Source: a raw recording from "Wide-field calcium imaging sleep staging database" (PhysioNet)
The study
A collection of GCaMP recordings of 12 mice at 16.81 Hz, divided into 10 s epochs scored as wake, NREM sleep, REM sleep or artefact. It pairs cortical calcium imaging with sleep staging.

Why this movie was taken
It is one recording of many, not chosen for what it shows; this minute was picked to hold a change of state if there was one. It is live widefield imaging of the whole dorsal cortex, front apparently up; single cells are not resolved. Authors' scores: REM 0-10 s, awake 10-30 s, NREM 30-50 s, awake 50-60 s. No stimulus is mentioned; the exact GCaMP version and genotype are not given. Grey shows processed GCaMP signal, a report of calcium: mid-grey baseline, white +2.1%, black -2.1%, one contrast throughout; outside the brain is black. The whole-brain mean appears to have been removed, so shared slow waves are hidden and regions can look opposed. There are 504 frames over 60 s (about 0.12 s apart), each the mean of 2, enlarged 4-fold. Scale not recorded.

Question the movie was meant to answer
Does the spatial pattern or timing of relative cortical calcium signal differ between the scored states, and if so, where and when?

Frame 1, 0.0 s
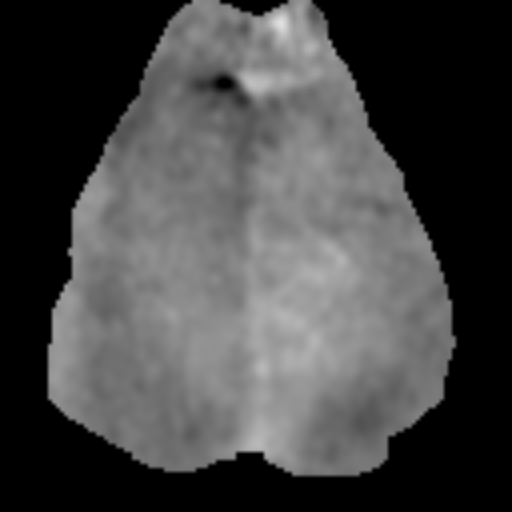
The system is the mouse dorsal cortex, two hemispheres meeting at the midline, with frontal and motor areas toward the nose, somatosensory areas at the sides, and retrosplenial cortex beside the posterior midline with visual cortex lateral to it. When neurons fire, calcium enters and GCaMP brightens, so each point reports pooled activity of many cell bodies and processes. Thalamic input and long-range connections, including callosal ones, usually make matching areas rise and fall together, while brainstem and basal forebrain modulators set the state. In other work, NREM brings slow alternation of firing and silence, whereas REM and wake cortex is more desynchronised. The recording asks whether regional balance changes across these states; with the mean removed, it shows only which areas lead or lag the rest.

The animal is scored as in REM. Most cortex sits close to baseline, with slightly higher relative calcium along the posterior midline and in medial-parietal cortex of one hemisphere, and lower calcium, by about 0.3%, in visual cortex of both hemispheres, most obvious far posterolaterally on the raised side. The posterior midline could fit the retrosplenial activity reported in REM, but the sagittal sinus lies there too. The sharp dark-bright pair at the frontal midline is probably vessel or movement signal, not neuronal. One frame cannot establish a state pattern.

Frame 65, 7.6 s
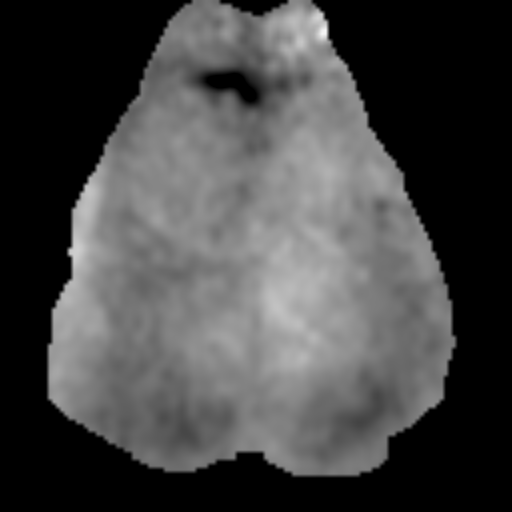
The cortex holds a fairly steady regional balance through this REM epoch, with no travelling wave or regional switch visible. Visual cortex stays below the brain-wide mean in both hemispheres and sinks a little further, from about -0.3% to -0.4 or -0.5%, while medial-parietal cortex of one hemisphere stays raised. Paired low visual areas fit shared thalamic or callosal drive, but mean removal means they may simply be rising less than the rest. The pattern does not match other cortex-wide calcium imaging, in which visual and retrosplenial areas are relatively more active in REM (PMC9653484).

The clearest change is at the frontal midline, where the dark patch nearly vanishes at about 3 s, returns by 4.3 s, then deepens and spreads across the midline by 6.3 s. Its sharp, vessel-like shape near the frontal venous confluence suggests blood or slight movement rather than neurons: in other work REM brings large increases in cerebral blood volume (PMC7758068), and haemoglobin absorbs GCaMP light. The posterior midline ridge comes and goes as a thin line, which weakens the earlier retrosplenial reading and favours the sinus.

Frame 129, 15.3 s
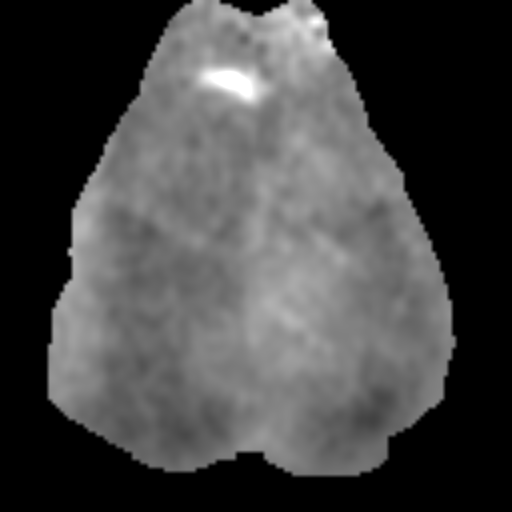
The cortex crosses the scored REM-to-wake boundary at 10 s without an abrupt regional change. Visual areas stay the lowest on both sides, though they drift closer to the mean around 12.8 s and dip again by 15.3 s. In other work, waking replaces cholinergic REM drive with combined noradrenergic and cholinergic arousal; any global calcium shift this caused would be removed with the mean.

The abrupt events come later and are local. The frontal midline patch, still dark at 13.5 s, turns bright at 13.6-13.8 s, is dark again by 13.9 s, and is bright once more from 14.4 s through 15.3 s, each flip taking only 0.1-0.3 s within much the same vessel-like outline. Cerebral blood volume is higher in sleep than in wake (PMC7758068), but a fall on waking should be slow and one-way, so these flips fit slight brain or vessel displacement better. They come more than 3 s into scored wake, so the patch does not simply track REM. One hemisphere's somatosensory and parietal cortex also reads lower at 15.3 s, too recent to call a state pattern.

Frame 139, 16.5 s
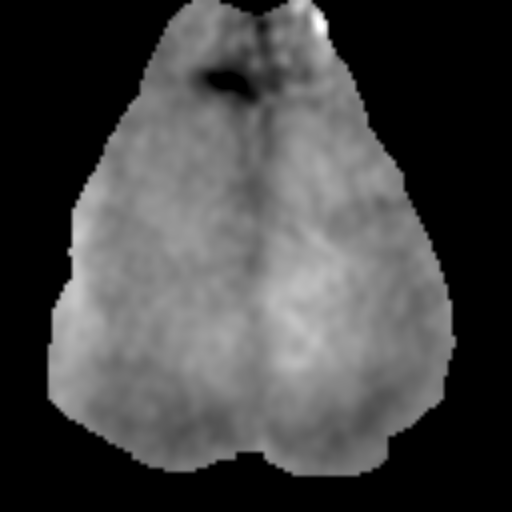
The awake brain probably shifts slightly under the window here, or its large veins change volume. The frontal midline patch flips from strongly bright at 15.6 s to dark by 15.9 s, then deepens through 16.2 s within much the same vessel-like outline. By 16.5 s the darkening runs back along the midline, partly as two thin parallel lines, as the edges of the sagittal sinus might appear. A reversal within about 0.3 s is quicker than state-related blood-volume changes, which usually take a second or more, so movement again fits better. Reduced activity in medial frontal cortex beside the sinus could add to the broader dark strip, but cannot be separated.

Away from the midline, the somatosensory and parietal cortex that read low at 15.3 s returns close to the mean, so that dip was transient. The opposite medial-parietal cortex stays raised and both visual areas stay low, much as in scored REM.

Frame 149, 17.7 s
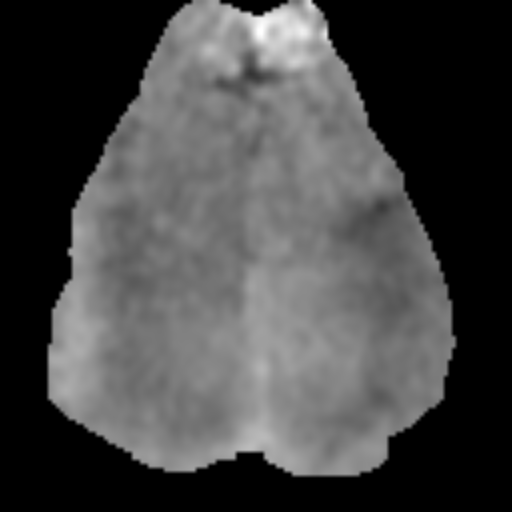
The cortex shifts its regional balance within scored wake: over about a second, lateral somatosensory cortex falls below the brain-wide mean on both sides while visual cortex climbs back toward it. The fall shows first in one hemisphere, around 16.8 s, and in the other by about 17.1-17.3 s. The raised medial-parietal patch fades, and the posterior midline becomes relatively higher. The gradual, roughly paired change fits shared thalamic or callosal drive, perhaps less whisker or body input as a movement ends, but no behaviour is shown, and slow blood changes remain possible. Because this reversal occurs inside one scored state, low visual signal is not a fixed feature of wake here.

The frontal midline darkening shrinks through 17.4 s. At 17.5 s the frontal half of the sagittal sinus goes dark for about 0.1 s while the confluence ahead of it brightens, then both reverse. That is too brief for vein filling and points to a small brain movement. Tissue ahead, frontal pole or perhaps olfactory bulb, brightens mainly on one side by 17.7 s; beside this vessel, neural activity and movement cannot be separated.

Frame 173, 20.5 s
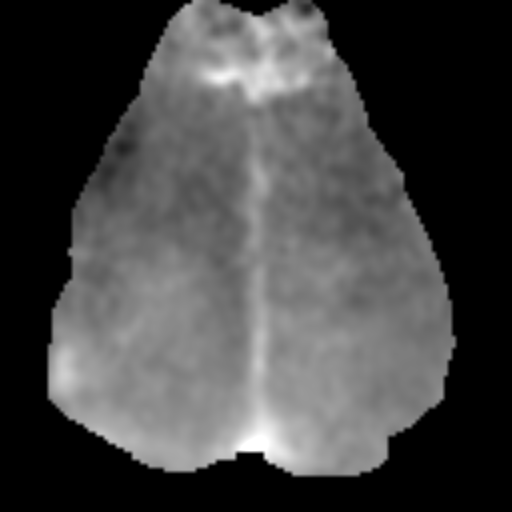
The awake cortex trades its lateral somatosensory dip for a front-to-back split. The paired low patches fade by 18.6-19.1 s, traces persisting in one hemisphere. At 19.5-19.6 s somatosensory and parietal cortex of both hemispheres jump by about 0.3% for roughly a quarter of a second, while the posterior sinus goes dark and one frontal pole or olfactory bulb dims. All three reverse together, so a brief movement, with or without a burst of firing, is likely. The lasting change is slower: visual cortex climbs to about 0.3% above the mean by 20.5 s while frontal and motor cortex sink to about 0.4-0.5% below it, with parietal cortex falling back between. This bilateral shift fits shared modulatory or thalamic drive, perhaps motor cortex quieting, but no behaviour is shown.

The frontal midline darkening deepens again at 18.1 s, largely clears by 18.6 s and is bright by 20.0 s. By 20.5 s the whole sagittal midline and its posterior end brighten too, which supports a shared venous or movement source. With the mean removed, vessels lacking GCaMP could also look bright when whole-brain calcium falls.

One hemisphere's posterolateral margin brightens from 18.1 to 19.6 s, then wanes, while its anterolateral margin darkens; one-sided edge signals more likely reflect movement or vessels than auditory cortex.

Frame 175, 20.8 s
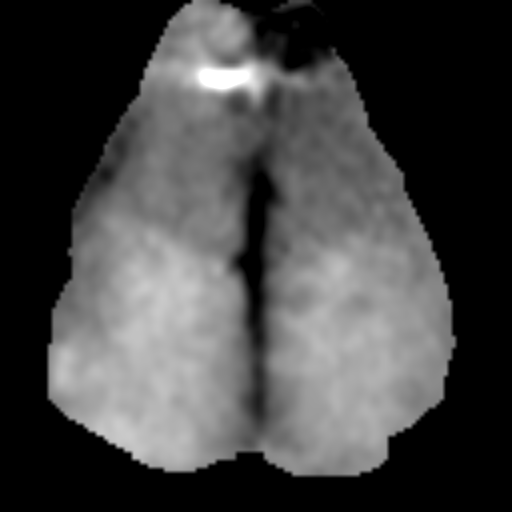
The awake posterior cortex gains abruptly on the front: parietal, visual and somatosensory cortex climb in both hemispheres from about 0.1% to nearly 1% within about 0.3 s, while frontal and motor cortex stay near or below the mean, darker in one hemisphere. A burst of calcium with a movement or arousal could produce a fast paired rise; facial movements in waking mice raise somatosensory and motor signals (PMC9653484), but motor cortex does not rise here. By 20.8 s the front edge of the gain is a straight, slanting line from the midline in one hemisphere, sharper than a cortical border usually looks and closer to a skull suture, so displacement probably contributes much of it.

The sagittal sinus reverses from bright to dark, beginning along its middle stretch at 20.6 s and reaching the posterior end by 20.8 s. That is too fast for a typical blood-volume change. With the mean removed, a vessel lacking GCaMP would darken if whole-brain calcium surged, so a hidden global rise is possible. It cannot explain everything: in the same 0.1 s step one frontal pole or olfactory bulb begins to go black while the other side stays bright, and the frontal vein patch brightens and moves toward that brighter side. Sideways brain movement fits these changes best.

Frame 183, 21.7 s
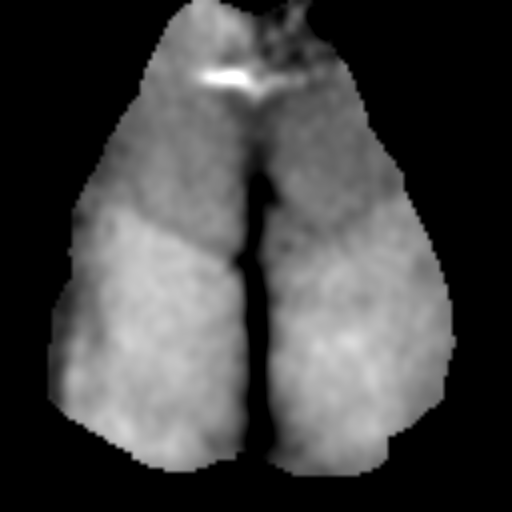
The awake posterior cortex reaches its highest relative signal around 21.2-21.4 s in both hemispheres, about 1.2% above the mean, then eases by 21.7 s while staying above frontal and motor cortex. The boundary sharpens into a line running from a midline notch forward and sideways on each side, straight in one hemisphere. That matches the coronal suture meeting at bregma better than any cortical area border. If the brain is imaged through intact skull, brain movement or pressure against the bone plates could change the light along this line. A real calcium rise may still lie beneath: medial motor cortex just ahead of the suture in one hemisphere brightens and fades with the posterior peak.

The sagittal sinus darkens and widens to its posterior end by about 21.2 s, then stays dark as the posterior signal wanes. Sustained displacement, venous filling or a persisting hidden global calcium rise could each explain that. One hemisphere's lateral margin darkens progressively, favouring some movement.

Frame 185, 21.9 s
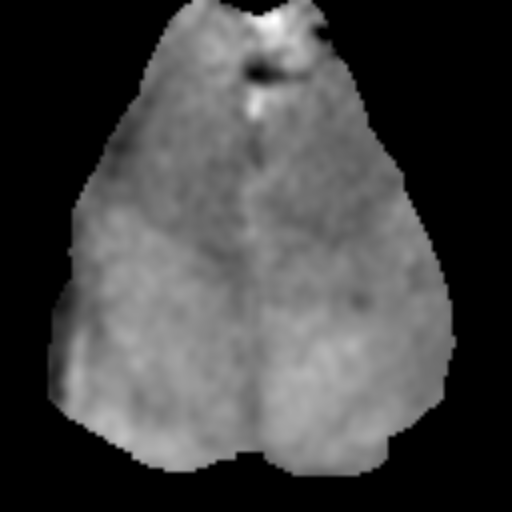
The brain or skull probably moves abruptly under the optics, ending most of the midline disturbance while the awake posterior cortex relaxes only partly. The sagittal sinus narrows but stays strongly dark at 21.8 s, then returns nearly to the surrounding level along its whole length by 21.9 s. That is too quick for a vein to empty, and faster than GCaMP fluorescence usually decays, so of the three causes I gave for its sustained darkness, venous filling and a hidden global calcium rise now look weaker than displacement. The frontal vein switches from bright to dark, and the dark side of the frontal pole or olfactory bulb turns bright, also fitting movement.

Parietal and visual cortex fade toward the mean in both hemispheres yet remain above frontal and motor cortex. Outlasting the sinus signal, this posterior excess could include real calcium. The suture-like edge softens but persists, and one lateral margin stays dark, so some displacement may remain.

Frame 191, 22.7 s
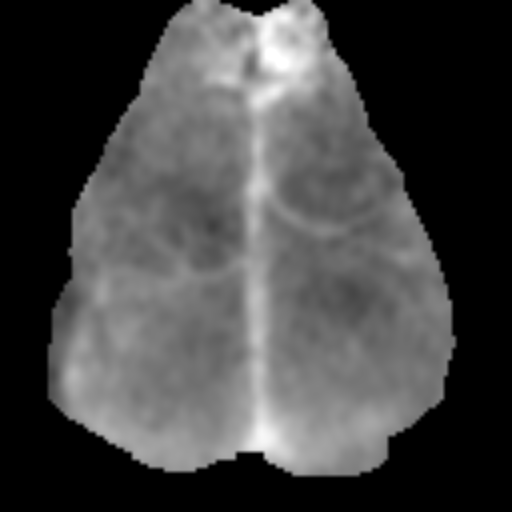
The awake cortex loses its posterior advantage: parietal cortex settles to the mean by about 22.2-22.3 s in both hemispheres, with a small visual excess left mainly in one. Over the next 0.4 s the sagittal sinus brightens to about 0.8% above baseline along its length to its posterior end, together with thin curved lines joining it from each side. These lines run where the suture-like edge was dark about a second earlier, so they are more likely coronal suture than bridging veins. Structures that hold little GCaMP would all look brighter at once if calcium across the cortex were falling and the mean were then subtracted, and this pace, slower than the jump at 21.9 s, suits GCaMP decay after a shared burst. A hidden global fall is therefore possible here; brain settling or falling blood volume could do the same.

Meanwhile medial motor cortex in one hemisphere, and frontal and parietal patches in the other, darken progressively, the parietal patch to about -0.5%, perhaps quieting more than the rest. The patches are not mirror images, which argues against a simple paired drive. One frontal pole or olfactory bulb brightens alone, probably movement or vessel signal.

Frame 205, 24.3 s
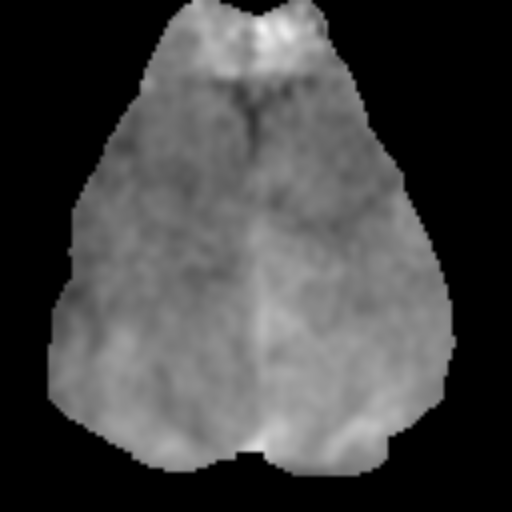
The awake cortex returns to a weaker form of its front-to-back split. The uneven motor, frontal and parietal patches have largely faded by 23.3 s, and from then on parietal and visual cortex sit modestly above frontal and motor cortex in both hemispheres, more so in one. Those patches were therefore transient, perhaps the tail of the earlier burst. The posterior gain is shallower than at 20.8-21.4 s, and could mean either more activity there or less in front.

The sagittal sinus loses its brightness over about a second, and its frontal stretch turns dark from 23.5 s while the middle stays faintly bright. By 24.3 s the darkening forks along the frontal venous confluence. One hidden global calcium change should shift the whole sinus alike, so it cannot explain this alone; the slower pace now allows local venous filling, though movement remains possible. The curved suture or bridging-vein line in one hemisphere also turns from bright to dark. The tissue ahead of the fork, now bright on both sides, is probably olfactory bulb.

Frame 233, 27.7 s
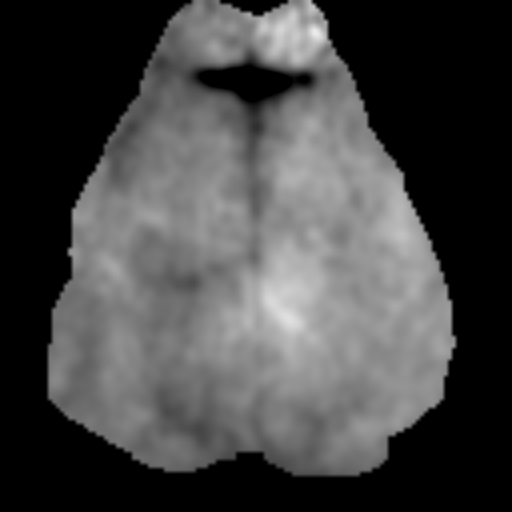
The awake cortex swings through a slow, fairly symmetrical dip and then redistributes its activity. From 25.4 s somatosensory and parietal territory, reaching into motor cortex, sinks below the mean in both hemispheres, deepest around 26.0 s and mostly recovered by 27.1 s, while lateral and visual margins stay higher. The whole sagittal sinus brightens with the dip and loses that brightness as it recovers, which fits a hidden global calcium fall led by these areas, though blood volume could contribute. Waning arousal is possible, since NREM is scored from 30 s, but one swing cannot show it.

By 27.7 s the front-to-back split has reversed: visual cortex falls below the mean on both sides, motor cortex rises, and medial-parietal or retrosplenial cortex brightens mainly in one hemisphere. Its sharp oblique streak may be a vessel.

The venous confluence behind the olfactory bulbs darkens, clears, then turns black as the front half of the sinus darkens. It darkens briefly at 24.9 s without the sinus, so a local venous or movement source must add to any global signal.

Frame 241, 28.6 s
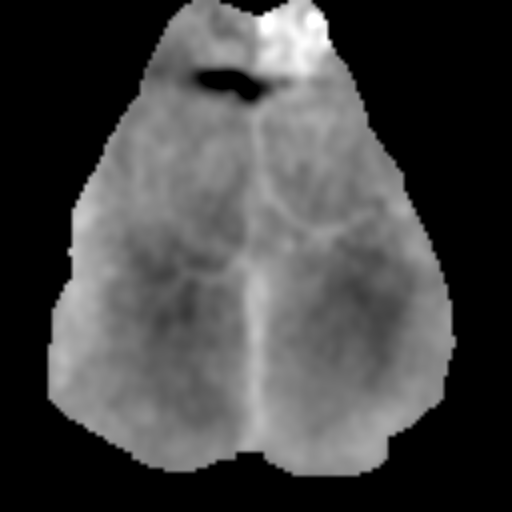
The awake cortex drops into a second, roughly symmetrical dip about 2.5 s after the one that was deepest at 26.0 s. It begins as a step: somatosensory and parietal cortex of one hemisphere goes from about 0.5% above the mean to 0.3% below it between 27.9 and 28.1 s, the other side falls less, and both reach about -0.7% by 28.6 s. The low territory sits farther back than before, while the lateral and posterior margins stay higher. The sagittal sinus brightens within the same fifth of a second, which could mean a hidden global calcium fall led by these areas as a synchronised silence begins. So abrupt a change in vessel and cortex together also fits a small brain movement, and two dips do not establish a rhythm.

The reversed front-to-back split was brief: visual cortex recovers most of the way by 28.1-28.6 s, and the one-sided medial-parietal or retrosplenial patch fades by 28.5 s. Thin bright curves appear on each side at 28.1 s along the line that was dark at the 21.2-21.4 s peak, so they more likely mark the coronal suture than a vein, which adds to the case for movement.

The dark venous confluence retreats toward one side as the opposite olfactory bulb brightens, so local movement or blood probably adds to the signal.

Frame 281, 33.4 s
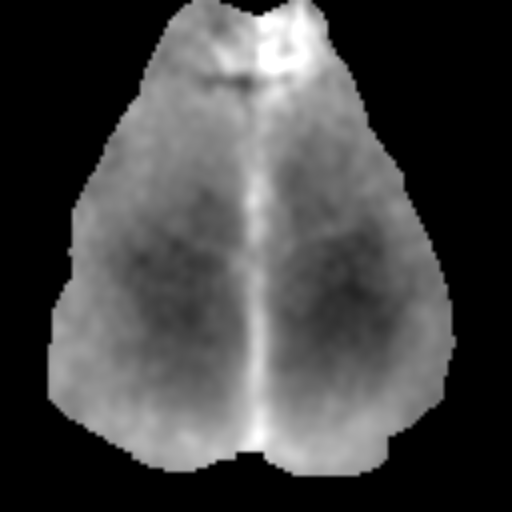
The cortex carries its somatosensory and parietal dip across the scored wake-to-NREM boundary at 30 s, without an abrupt switch. The dip eases by 29.5 s, deepens to about -0.9 to -1.0% on both sides by 31.0 s, partly eases by 32.2 s, mostly in one hemisphere, and is deep again at 33.4 s, reaching -1.1% on that side and spreading toward medial motor cortex. The territory never rises above the brain-wide mean, so a lowered level with fluctuations on top fits better than separate swings. Falling arousal drive, with more synchronised silent periods in these areas, is a plausible cause. The two deepest points lie more than 2 s apart, longer than typical slow-wave cycles, though waves shared by the whole cortex would be removed with the mean.

The sagittal sinus brightens along its whole length at 33.4 s, again fitting a hidden global calcium fall, though reduced blood volume could contribute. The venous confluence behaves partly separately: its midline part turns bright at 29.5-29.8 s and is dark again by 30.1 s, then the darkening extends back along the sinus by 31.8 s, spreads to both sides by 32.6 s, and nearly clears by 33.4 s, so local blood or movement still adds to the signal.

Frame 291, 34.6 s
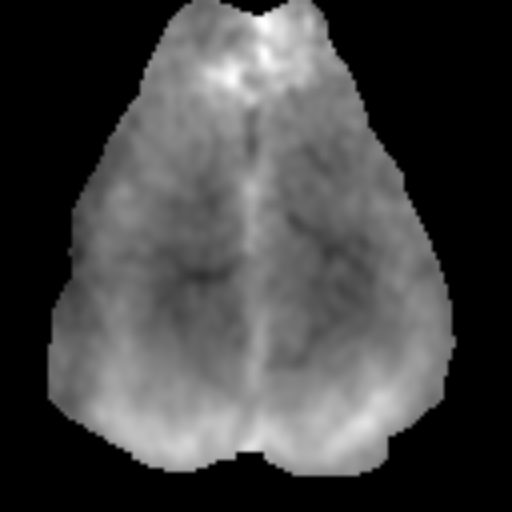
The cortex partly recovers from its somatosensory and parietal dip within scored NREM. The dark territory weakens on both sides by 33.6 s, fluctuates, and ends patchier but still below the mean, while visual cortex rises on both sides. This paired shift could mean firing is returning after a synchronised quiet period, though higher visual signal may partly be relative. A sharper oblique band near one posterior margin could include a vein or bone edge.

The sagittal sinus dims gradually from 33.8 s, fitting recovery of hidden global calcium. Its frontal stretch turns dark by 34.6 s, however, while the middle stays bright, so local blood probably contributes. Thin dark branches emerge in one hemisphere's parietal region from 33.8 s and the other's from 34.2 s, on courses different from the earlier bright lines. They are probably surface vessels absorbing more light as they fill, and NREM is associated with increased blood volume in other work. One lateral margin also darkens alone, so slight movement remains possible.

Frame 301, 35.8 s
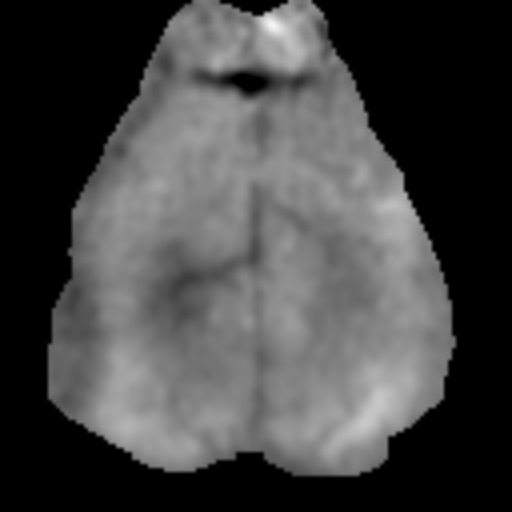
The cortex recovers from its somatosensory and parietal dip in one hemisphere only, still within scored NREM. The low territory holds on both sides until about 34.8 s; one side then climbs from about -0.8% to close to the mean by 35.7 s, while the other stays near -0.6%. The visual excess shrinks on both sides. A one-sided recovery suggests that each hemisphere's firing can return separately despite callosal links, unless a local blood or optical change masks the other side. The sagittal sinus reverses at the same time: its middle and posterior stretches lose their brightness by 35.2 s and form a dark line from 35.4 s. This mirrors the bright sinus during the dip and fits a hidden global calcium rise as firing returns, though venous filling could contribute.

The venous confluence darkens from 35.2 s and is black by 35.5 s, with arms running between the olfactory bulbs and frontal cortex, matching the rostral rhinal veins that leave the rostral confluence (PMC10944460). The frontal sinus weakens as the rest darkens, so local blood or movement must add to any global signal. One dark parietal branch, lying in the hemisphere that stays low, now visibly joins the sinus, supporting a draining vein; the opposite branch fades, so sustained NREM vessel filling looks less likely.

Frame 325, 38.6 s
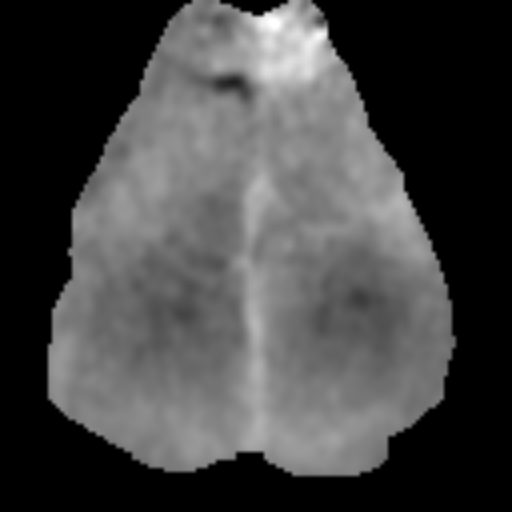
The cortex restores a paired somatosensory and parietal dip in scored NREM. The hemisphere that had recovered near 35.7 s falls back from about -0.1% to -0.6% by 36.2 s and is lowest, about -0.9%, near 36.9 s, while the other had stayed low throughout. Both then become shallower and more diffuse but persist at about -0.6%. The returning match between sides suggests shared thalamic or callosal timing of another quiet period, though similar dips occurred in scored wake.

The sagittal sinus turns from dark to bright, first posteriorly and then along its middle by 36.7 s, and keeps brightening as the dip softens and the visual excess fades. That could mean calcium is now falling across more of the cortex, leaving less regional contrast, but falling venous blood volume would also brighten the sinus. The dark parietal branch is lost by 36.3 s, probably too quickly for blood drainage alone.

The venous confluence shrinks more slowly, losing the arm beside the brightening olfactory bulb by 37.7 s. Its one-sided change points to local blood or movement.

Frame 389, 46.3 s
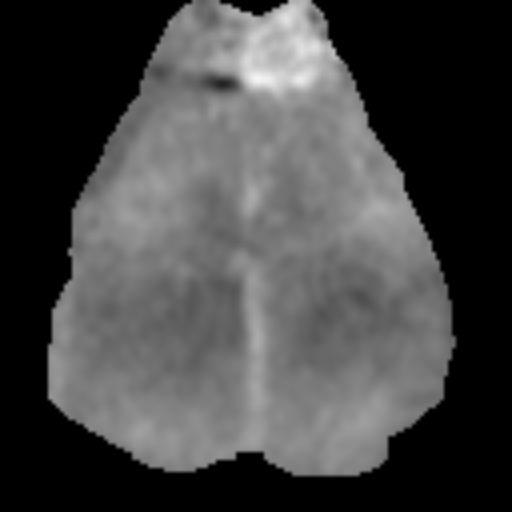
The cortex stays in its somatosensory and parietal dip throughout this scored NREM stretch, but the depth varies. The low territory is shallow near 40.0-40.5 s, deepest at 41.9-42.4 s at about -0.75% on both sides, when motor cortex also falls and visual margins brighten, weaker at about -0.35% by 43.8 s, then low again near 44.8 s in one hemisphere only, which reaches -0.7% as the other stays near -0.3%. Recurring synchronised quiet periods in these areas would fit, but the swings last seconds and are not always paired, so they are not obviously single slow waves.

The sagittal sinus again brightens with the dips. At 43.8 s it darkens frontally and nearly vanishes posteriorly, while dark parietal branches reappear in both hemispheres, one joining the sinus. This repeats much of the 35.8 s pattern, fitting a hidden global calcium rise, possibly with brief venous filling.

The venous confluence is bright from about 41.9 to 43.3 s, dims with one arm dark at 43.8 s, is intensely bright at 44.4-45.2 s, and shows a dark arm on one side again from 45.7 s. Its two bright phases coincide with the deepest dip and with the one-sided dip, so it is not independent of the cortex. A movement or blood change could affect both, or the vessel could look brighter as cortical calcium falls.

